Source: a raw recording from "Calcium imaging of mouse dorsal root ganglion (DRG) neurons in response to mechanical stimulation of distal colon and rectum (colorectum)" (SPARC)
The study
The authors remove mouse colorectum with its nerves and T12 to S1 dorsal root ganglia (DRGs), keep them at 32–34°C, and image neurons during distension, mucosal shear and chemical stimuli, to learn which colorectal afferents respond and where they lie.

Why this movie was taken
It is one of many recordings, each of one ganglion under one stimulus. Here it is the L5 DRG of a female mouse, 21.7 weeks, zymosan group (not explained in the record). VGLUT2 sensory neurons express GCaMP6f, brighter when calcium rises. The file name suggests graded distension (15 to 60 mmHg); onset times are not recorded. Top: widefield fluorescence, reduced in size. Bottom: the same field, aligned, showing each spot's rise over its baseline relative to its surroundings (black none, white 4%), lightly smoothed. It hides whole-field changes; focus shifts, movement or debris can light it up, and rings or crescents are probably dust. 175 frames, 0 to 34.8 s; one in 12 of 2100 was kept, so brief events may be missed. Scale not recorded. Few neurons in a ganglion serve the colon; the movie was not chosen for its content.

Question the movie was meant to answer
Do any neurons in this ganglion change their calcium signal during the stimulus, and if so, where and when?

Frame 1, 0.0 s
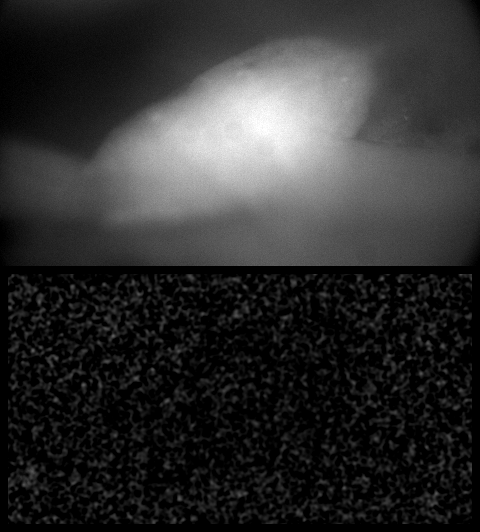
The L5 dorsal root ganglion holds the cell bodies of sensory neurons, each sending one axon branch out to the periphery and another into the spinal cord. Here it is the bright, spindle-shaped swelling, continuous with dimmer tissue at its ends that is probably nerve or root. In a colonic afferent, stretch of the gut wall opens mechanosensitive channels at the ending. If the depolarisation reaches threshold, spikes travel along the axon and can invade the soma, where voltage-gated calcium channels admit calcium and GCaMP6f brightens. The probable distension therefore asks which somata receive spikes from the bowel. Very few should: most L5 neurons are known to serve the hindlimb, and an earlier study of mouse L5 to S1 ganglia found only 7 of 791 colorectal afferents in L5, all of them high-threshold muscular afferents that answered noxious pressures (PMC6513768).

At the start no neuron shows a calcium rise. The ganglion's glow is resting GCaMP6f fluorescence from many overlapping somata, plus some tissue autofluorescence, so it marks where the reporter is rather than who is firing. Only a few faint cell-sized spots can be made out near the upper edge. The rise map holds only fine speckle, weaker over the bright ganglion than over the dim surroundings, as photon noise would be. The neurons appear to be at rest, although whether the stimulus has begun is unknown.

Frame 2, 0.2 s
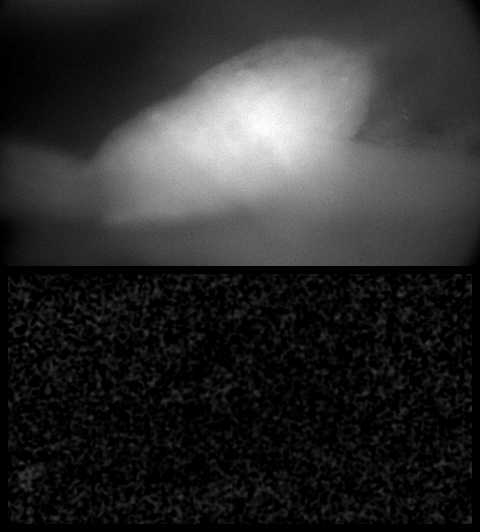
No neuron in the L5 ganglion changes its calcium detectably over these 0.2 s. The speckle rearranges between the two moments and weakens by about a third across the whole field, so it is noise; a soma that had fired would keep a compact, cell-sized spot in place. In other neurons GCaMP6f takes roughly a tenth of a second to brighten after spikes and several tenths to fade, so a strong burst should have left a trace here. A few spikes in a deep soma could still be lost under the glow of overlapping cells.

One faint, diffuse patch does persist, but it lies outside the ganglion, along the lower edge of the dim tissue at its tapered end, which is probably nerve or root. With no cell outline and a tissue edge there, slight movement or a focus difference from baseline is likelier than calcium entering an axon bundle.

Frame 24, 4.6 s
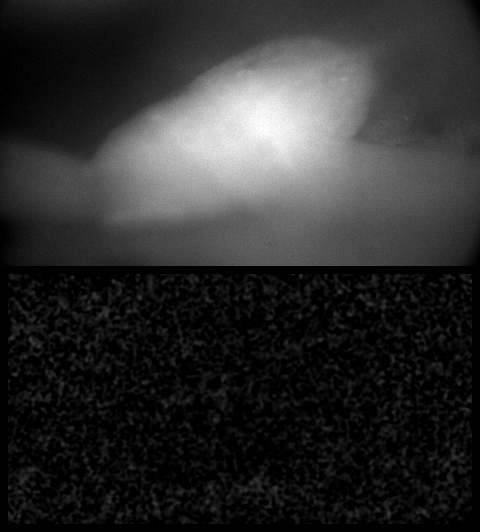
The L5 neurons stay quiet over these 4.4 s: no soma shows a calcium rise that stands out from the noise and holds its place. The few cell-sized spots near the upper edge of the ganglion keep the same brightness, so they are probably cells with more reporter or a shallower position rather than cells that are firing. Sustained firing, as slowly adapting colonic stretch afferents show during a held distension in other recordings, should have built up a lasting signal in a shallow soma. Either the pressure has not yet risen, or no visible neuron here is driven by it. Isolated spikes could still be missed.

DRG somata receive almost no synaptic input, so silence is expected unless spikes arrive from the periphery or arise ectopically.

The diffuse patch beside the tapered end waxes and wanes in place without growing, which fits slight tissue movement or focus change better than axonal calcium.

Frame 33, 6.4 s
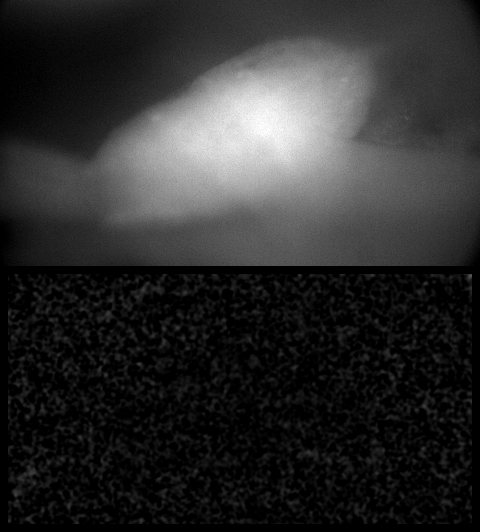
The L5 neurons remain quiet for another 1.8 s, with no soma showing a calcium rise that stands above the noise and stays in place. The shallow cells near the upper edge keep their resting brightness. A couple of faint, roughly cell-sized smudges lie over the upper half of the ganglion at 6.4 s, but they are no stronger than the surrounding speckle and have no clear build-up before them.

The stimulus, however, has probably just begun. Between 6.0 and 6.4 s the whole field of raw fluorescence dims abruptly by about 2%. The loss is proportionally larger in the dim nerve than in the ganglion, so it is not falling calcium in the neurons. Its cause is unknown, but other recordings of this ganglion share it: it comes in one block of about 22 s during mucosal flow, and in four blocks of nearly 5 s during another distension. It therefore probably marks the stimulus being on.

Six seconds without a sustained rise would then be the resting state before pressure rises. The diffuse patch beside the tapered end follows a tissue margin rather than a cell outline and is still not growing, so movement or focus drift probably explains it.

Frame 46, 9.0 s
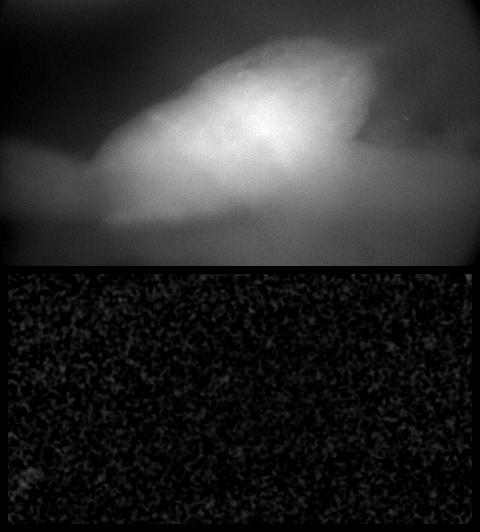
One soma may be starting to admit calcium, about two seconds into what is probably the first distension step. The field has stayed about 2% dimmer since 6.4 s without visible tissue displacement, as a weak first stretch might leave it. A faint, compact spot appears at 8.6 s inside the ganglion, beside its bright core on the side toward the tapered end, and stays in place through 9.0 s. It is only a little above the strongest speckle, so it is a candidate rather than a response. A few spikes entering the soma would fit, and so would the beginning of a slow build-up.

The other visible neurons stay silent. The two cell-sized smudges over the upper half at 6.4 s have not persisted, so they were noise, and the shallow cells near the upper edge keep their resting brightness.

The recurring patch beside the tapered end nearly vanishes by about 7.0 s and returns weakly by 9.0 s. Firing axons could in principle do this, but a rise confined to one patch at the tissue margin, rather than running along the fibres, fits slight movement better.

If pressure is already up, no visible neuron answered its onset, as expected where low-threshold colonic afferents are rare.

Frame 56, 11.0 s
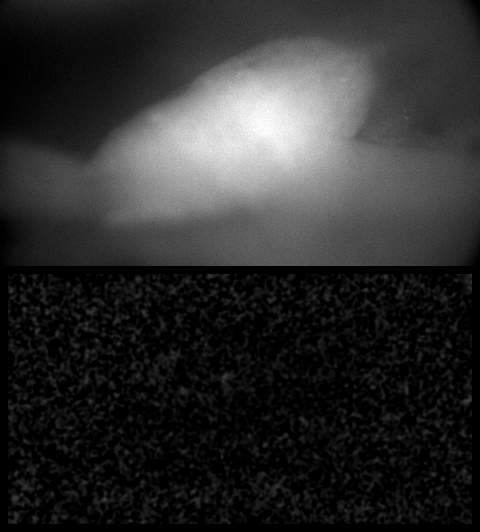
One neuron in the L5 ganglion has probably fired, giving the first convincing calcium signal of the movie. The compact, roughly cell-sized spot beside the bright core, on the side toward the tapered end, was only a hint from 8.6 s. It strengthens sharply at 9.4 s, peaks near 9.6 to 9.8 s at about 1.8% over its surroundings, halves by 10.2 s and lingers at roughly half strength through 11.0 s. It holds its place while the speckle around it reshuffles, and no tissue margin runs there, so noise or movement is unlikely.

A weak start, a sharper peak and a slow, uneven fall suit irregular spikes with a short burst among them, each admitting calcium that is then pumped out. The rise is small, probably because glow from overlapping cells dilutes it.

The probable first distension step ends at about 10.8 to 11.0 s, when the whole field regains its brightness. The neuron therefore peaked some three seconds into the step and was fading before it ended. A stretch-sensitive ending should answer the pressure rise more promptly, so spontaneous firing fits at least as well. Its neighbours stay quiet, so whatever drives it is cell-specific.

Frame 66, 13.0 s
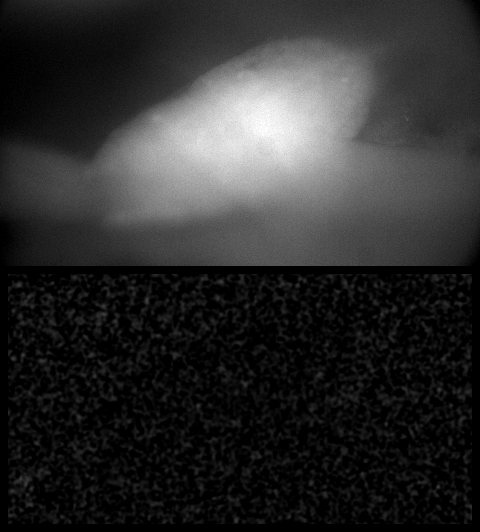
The neuron beside the ganglion's bright core returns to rest, probably with a little further firing on the way. Its spot weakens from 11.0 s, is lost in the speckle by 11.6 s, reappears faintly in the same place at 12.0 to 12.6 s, and is gone by 13.0 s. Return to exactly that site makes chance noise less likely, although the second rise alone, under 1%, would not count as a response. GCaMP6f clears within a few tenths of a second, so slow decay alone would not explain it; one or a few late spikes probably would.

This second rise comes while the stimulus is probably off. A second probable distension step follows only at about 12.7 s, when the field dims again and the whole ganglion shifts by about a fiftieth of a cell's width, as if the filling gut were pulling gently on its nerve. Firing between steps, and fading as the next begins, suits spontaneous activity better than stretch.

No other soma joins in, and the patch beside the tapered end continues without spreading, so there is still no sign of a population response.

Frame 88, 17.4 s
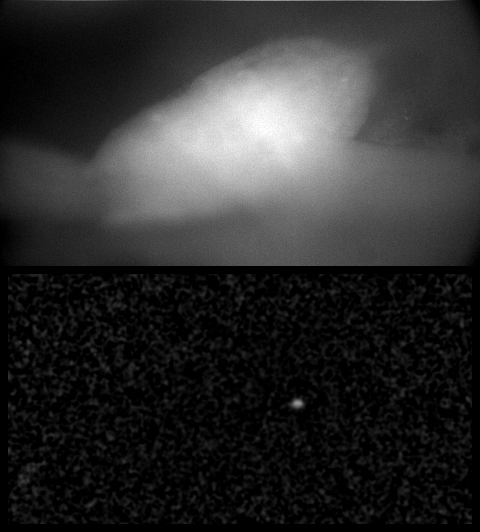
A second neuron in the L5 ganglion has very probably fired, more strongly than the first. A compact, cell-sized spot stands far above the speckle at 17.4 s, just beyond the bright core toward the blunt end, across the core from the earlier cell. It is barely discernible at 16.6 s, passes half its height just after 17.0 s and reaches about 3% at 17.4 s. This steady climb over 0.8 s suggests spikes arriving in succession and opening voltage-gated calcium channels, rather than one brief burst. No tissue margin or dust ring lies there. The local rise is probably diluted by glow from overlapping cells, so the change within the soma may be larger.

The timing argues against a simple stretch response. The second probable distension step has lasted since 12.7 s, with the field dimmed and the ganglion slightly displaced throughout, yet this neuron stays silent for nearly four seconds of it. Its calcium then starts to rise about 0.6 to 0.8 s before the field and ganglion return to rest at 17.4 s. So neither the onset nor the release of pressure triggered it, unless the wall's tension changed late in the step.

The first neuron shows no clear renewed rise, and no other soma joins in. Spontaneous firing is the likelier explanation.

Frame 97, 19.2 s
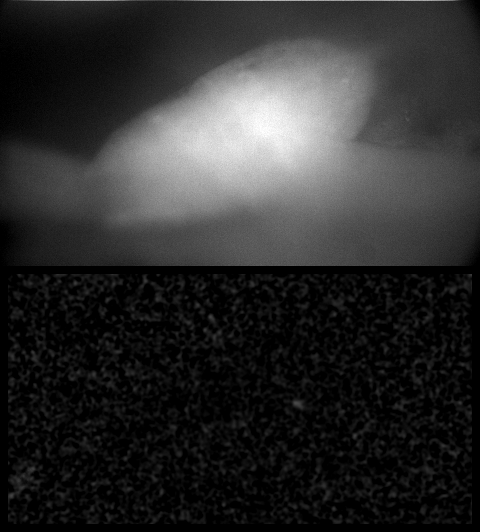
The second neuron keeps its calcium high for a little over a second, then largely recovers, which confirms it as a real response. Its spot stays strong in exactly the same place, beyond the ganglion's bright core, from 17.4 to 18.6 s, at about 3%. It weakens from 18.8 s and is below 1% at 19.2 s.

In DRG somata of a similar preparation, GCaMP6f followed separate spikes up to 4 per second and blended into a raised plateau at about 8 per second (PMC6513768). A level plateau of this length therefore probably means a train of several spikes per second or more. Once they slowed or stopped, pumps and buffers cleared the calcium within roughly half a second.

The plateau falls in the pause between probable distension steps: the field and ganglion return to rest by 17.6 s and a third step begins only at about 19.0 to 19.2 s. Sustained firing with the gut released is not what a slowly or rapidly adapting stretch afferent would give. The fall also starts before the third step, so displacement did not cause it, though the shift at 19.2 s could have sharpened it slightly. The first neuron and the other visible somata stay quiet, so the activity remains confined to one cell.

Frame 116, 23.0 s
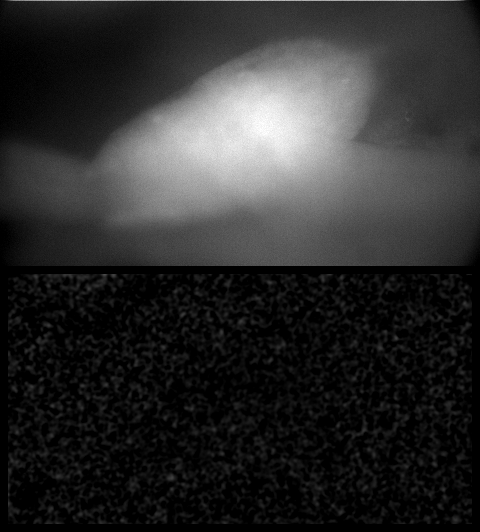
The second neuron finishes its recovery and the L5 ganglion becomes quiet, although a third probable distension step lasts throughout. The neuron's spot beyond the bright core stays near 1% until about 20.2 s, is lost in the speckle by 20.6 s and does not return by 23.0 s. The fast main fall thus gives way to a weak tail of a little over a second, which is level rather than smoothly decaying. A few last spikes would explain that best; calcium slowly released by buffers or mitochondria would more likely decline steadily.

During this step the field is dimmed and the whole ganglion is displaced about twice as far as in the second step, still by less than a twentieth of a cell's width. A pull that grows from step to step fits rising pressure in the gut. The second neuron nevertheless goes silent and stays so, and the first shows no rise, so greater stretch recruits neither of them. A colonic afferent whose threshold had been crossed earlier should have answered again here.

The patch beside the tapered end comes and goes independently of either neuron, which further favours slight tissue movement.

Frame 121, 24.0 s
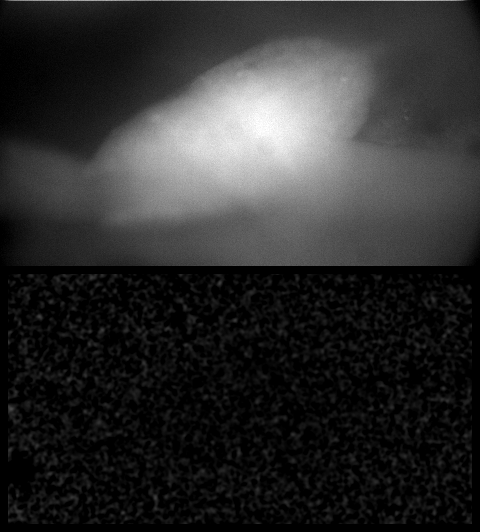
The L5 neurons stay at rest for another second, through the end of the third probable distension step: no soma shows a calcium rise that stands above the noise and stays in place. Neither neuron that fired earlier has resumed, so release of pressure does not excite them either.

The release itself is visible in the tissue. Between 23.6 and 24.0 s the field regains its brightness and the displaced ganglion moves back to its resting position, which is why a shallow cell near the upper edge at the blunt end looks crisper at 24.0 s without any local rise of its own. The gut, emptying, has probably let go of the nerve.

Outside the ganglion, a patch along the lower edge of the probable nerve or root dims well below baseline from about 23.2 s, with a faint rim, and moves outward by 24.0 s. It starts before the release, so something loose probably drifted in, and its outward move comes as the tissue returns. Axonal calcium would not behave this way; moving tissue or passing material is likelier.

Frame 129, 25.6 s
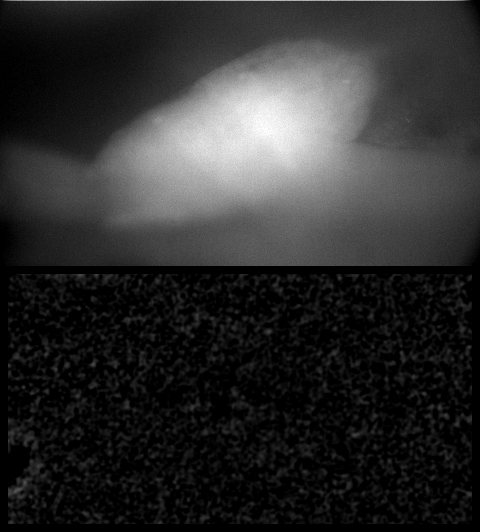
The L5 neurons remain quiet in the pause and at the start of a fourth probable distension step, and neither of the two that fired earlier resumes. A small spot at the ganglion's upper margin is faintly visible at 24.8 and 25.0 s but gone by 25.4 s. It barely exceeds the speckle and sits on a tissue edge, so it is not convincing calcium entry.

The fourth step begins at about 25.4 to 25.6 s, when the field dims again and the ganglion, with its shallow cells, jumps together by nearly a tenth of a cell's width. This is the largest shift so far and the latest of a growing series, as expected if each higher pressure pulls harder on the attached nerve. Even this onset brings no soma above the noise at once.

Beside the tapered end, the dark patch largely clears by 24.6 s, then returns from 25.4 s with a clear bright rim at 25.6 s. Its return coincides with the new step, so distension is probably moving it, and tissue or loose material being displaced remains likelier than axonal firing.

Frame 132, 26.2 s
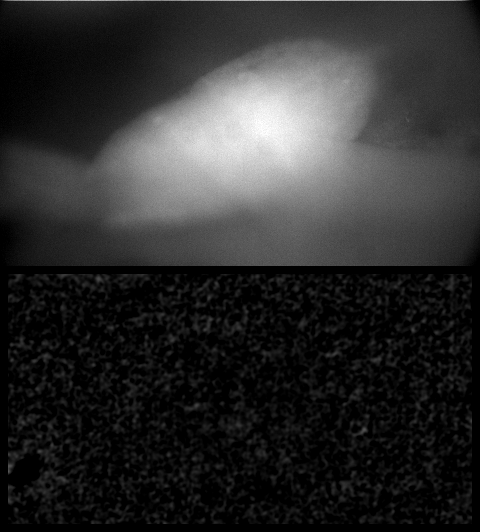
No soma in the L5 ganglion shows a clear calcium response in the first 0.6 s of the fourth probable distension step. This is when a rapidly adapting stretch afferent should fire most, so its absence counts against such a cell among the visible, shallow somata. A brief or deep response could still be missed while the tissue is displaced.

A weak, diffuse patch below the bright core, toward the tapered end, holds its place from 25.6 to 26.2 s. It lies several cell widths from where the first neuron fired, so it is not that cell resuming, and it appears with the tissue shift; movement of uneven background is likelier than calcium. The second neuron shows no renewed firing.

Where the blunt end meets the adjoining tissue, a small crescent sharpens by 26.2 s. It follows the rim of a dark ring that stays in the same place in another recording at a different depth, so it is dust revealed by the shift, not a filling soma.

Beside the tapered end, the dark patch moves inward toward the ganglion as its bright rim weakens, which again favours displaced tissue or material over axonal calcium.

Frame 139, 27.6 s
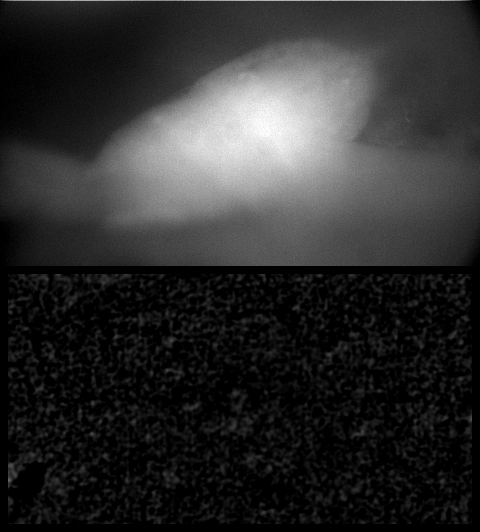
No L5 neuron shows a clear calcium response over these 1.4 s, although the fourth and probably highest distension step is being held. A slowly adapting afferent would be firing steadily now and should build a compact, lasting spot; none appears. The first neuron's own site is slightly below its baseline, and the second neuron stays quiet. Because the shift lowers the local signal at the first site by up to about 1%, a few spikes there could be hidden, but not a response like the one near 9.6 s.

The weak signals that do persist belong to the displacement. The diffuse patch below the bright core is steady and has no sharp rise, and it was present more faintly during the smaller shift of the third step. The small spot just above it and the thin crescent farther toward the tapered end both lie on rims of dust rings.

Beside the tapered end, the dark patch enlarges again and its rim partly returns, while the ganglion holds still in its displaced position. That part of the change is therefore loose tissue or material, not further pull on the ganglion.

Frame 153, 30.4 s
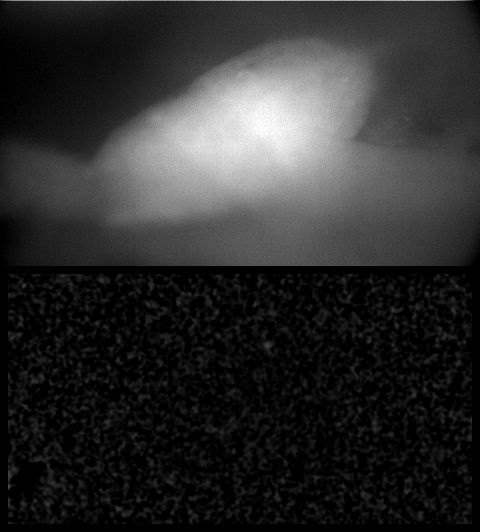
A third L5 neuron may be admitting calcium as the fourth probable distension step ends, but this is only a candidate. A compact spot, somewhat smaller than the earlier two, stands modestly above the speckle at 30.4 s, between the bright core and the ganglion's upper edge, away from the earlier cells. A faint, diffuse brightening lies there from about 28.4 s, and at 30.4 s it sharpens to roughly 1.5% over its surroundings. That is much weaker than the second neuron's response and has not yet been seen to persist.

The doubt is timing. At exactly 30.4 s the ganglion moves back from its largest displacement and the field starts to regain its brightness, and the shallow cells look crisper for the same reason. A cell coming back into place could brighten without calcium. Equally, release of the highest pressure could excite an ending, though no soma brightened this way when the third step was released.

The crescents, the diffuse patch and the other weak signals of the past five seconds vanish by 30.4 s, with the return, which confirms that they came from displacement. The first two neurons stay quiet, and the dark patch beside the tapered end remains.

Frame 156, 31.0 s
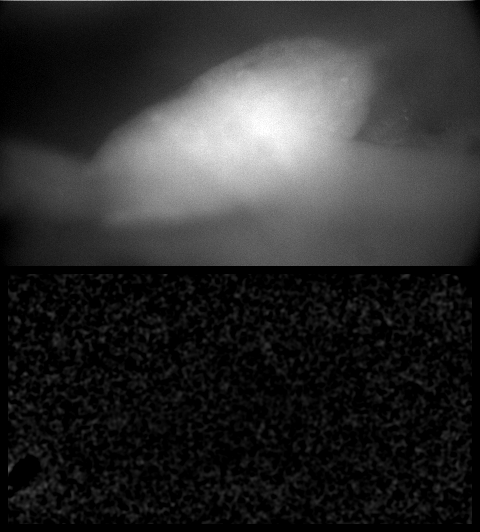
A third L5 neuron has probably fired weakly, which strengthens the candidate at 30.4 s without settling it. Its compact spot, between the bright core and the ganglion's upper edge, stays in place through 30.6, 30.8 and 31.0 s, losing about a quarter of its strength. Holding one place while the speckle reshuffles makes noise unlikely. A slow fall of this kind suits a few spikes spread over the interval, each admitting a little calcium, better than a single one.

Focus is now a weaker objection. The ganglion returned to its resting position at 30.4 s and has been still since, and the shallow cells near the blunt end stay equally crisp, so the fading is not the tissue slipping out of focus. The sudden start, in the same moment as the return, could still be partly movement.

The first two neurons stay quiet, so there is no shared response to the release of pressure. Beside the tapered end, the dark patch edges outward again although the ganglion is still, so loose material is likelier there than continued pull on the nerve.

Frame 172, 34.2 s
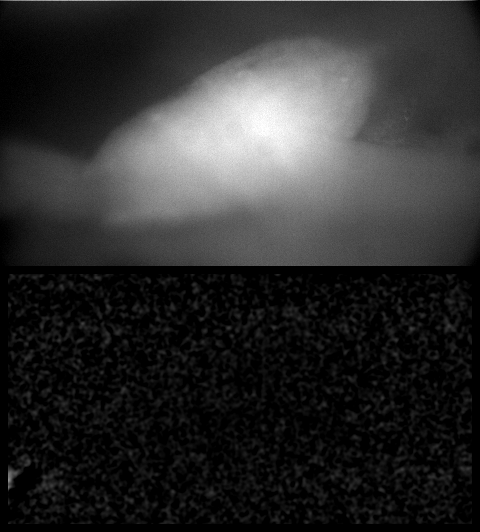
The L5 neurons fall quiet again over these 3.2 s, with the gut probably released. The third neuron's spot, between the bright core and the ganglion's upper edge, is still visible until about 31.6 s, lost in the speckle by 31.8 s, and does not return. It therefore lasted a little over a second, and its calcium has been cleared. It was the strongest compact spot in the ganglion after the release. The first two neurons show no renewed rise, and no new soma holds a signal above the noise.

The strongest change is again outside the ganglion. Beside the tapered end, a bright patch builds on the outer side of the dark one from about 33 s and is strongest so far at 34.2 s. The ganglion itself is still at its resting position, so this is probably loose tissue or material shifting; axonal calcium should not create a matching dark area.

One neuron has now responded clearly and two more probably, each once and at a different phase of the stimulus: about two seconds into the first step, near the end of the second, and at the release of the fourth. An afferent driven by distension should answer each step above its threshold. Sporadic spontaneous firing fits better.

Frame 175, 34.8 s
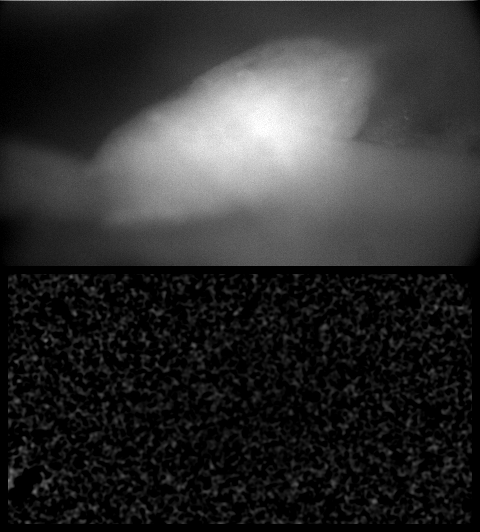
The L5 neurons end the recording at rest: over the last 0.6 s no soma shows a calcium rise that holds its place, and none of the three that signalled earlier resumes. The speckle strengthens at 34.8 s, but it does so across the whole field, including where there is no ganglion. That makes it noise, probably from less smoothing at the end of the recording, rather than many neurons firing together.

Beside the tapered end, the bright patch fades while the dark one stays, which still suits displaced tissue or material.

The movie therefore shows one clear response, near 17.4 s, just beyond the bright core toward the blunt end, and two weaker probable ones, near 9.6 s and 30.4 s. None recurs with the four probable distension steps, which dimmed the field at about 6.3, 12.7, 19.1 and 25.5 s for nearly five seconds each and, from the second onward, pulled the ganglion progressively farther. None fires steadily through a step, as a slowly adapting afferent should, or at each onset, as a rapidly adapting one should. Spontaneous firing is the likelier cause, although only the pressure trace or repeated trials could exclude a single, unreliable response to stretch.

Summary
Sensory neurons of the L5 ganglion carry signals from the periphery to the spinal cord. When spikes from an ending invade the soma, voltage-gated channels admit calcium and GCaMP6f brightens; clearance of the calcium dims it again. Most visible neurons stayed at rest throughout, although the gut was probably distended four times, at about 6.3 to 10.8, 12.7 to 17.4, 19.1 to 23.9 and 25.5 to 30.4 s. In each period the whole field dimmed by about 2%, and from the second onward the ganglion shifted, farther each time, as if its nerve were pulled harder. A first neuron, beside the bright core toward the tapered end, probably fired from about 8.6 s, peaked near 9.6 to 9.8 s and showed a weak second rise at 12.0 to 12.6 s. A second, across the core toward the blunt end, responded most strongly: calcium rose from 16.6 to 17.4 s, stayed about 3% up until 18.6 s, then fell quickly, with a weak tail lost by 20.6 s. A third, between the core and the upper edge, probably fired weakly from 30.4 s and was quiet by 31.8 s. All three were at rest by 34.8 s.

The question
Largely answered: one neuron clearly changed its calcium signal, just beyond the bright core toward the blunt end, at 16.6 to 20.4 s. Two more probably did, at 8.6 to 12.6 s and 30.4 to 31.6 s, but both were weak and the third began just as the ganglion moved back. None is convincingly a response to distension. The step times are inferred from the dimming and displacement, but they match the protocol of 15, 30, 45 and 60 mmHg for 5 s each used in earlier work (PMC6513768), and another distension recording of this ganglion shows the same four periods. Against them, the first neuron peaked three seconds into the weakest step and ignored stronger ones; the second began late in one step, fired on after release and ignored the next two; the third appeared only at the last release. The diffuse patch and crescents at 25.6 to 30.2 s came from displacement and dust. No slow rise was shared by the whole ganglion. Deep cells, rises below about 1% and very brief events could have been missed.

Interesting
1. The second neuron held its calcium high for over a second, which suggests a train of spikes. A soma at the same place also rose once, for about three seconds, in each of two mucosal-flow recordings, roughly 4 and 10 s after flow began, and stayed silent in another distension recording. I am confident that this is a real cell and fairly confident that it bursts spontaneously. Recording with no stimulus, then cutting the peripheral nerve, would test this and show where the spikes begin.

2. The ganglion's shift grew in steps with the probable distensions and was absent during mucosal flow, so it probably reports the gut pulling on the nerve. I am confident of the timing and less so of the mechanism; a pressure trace and video of the colon would settle it. Loose material beside the tapered end also moved, partly independently. What dims the field whenever either stimulus is on is unknown.

3. Silence of nearly all visible cells fits the rarity of colorectal afferents in L5, only 0.9% of those found in L5 to S1 in earlier work (PMC6513768). Zymosan might still have made a few neurons fire spontaneously, but that is a guess; the same recordings in untreated mice, and in L6, would test it.

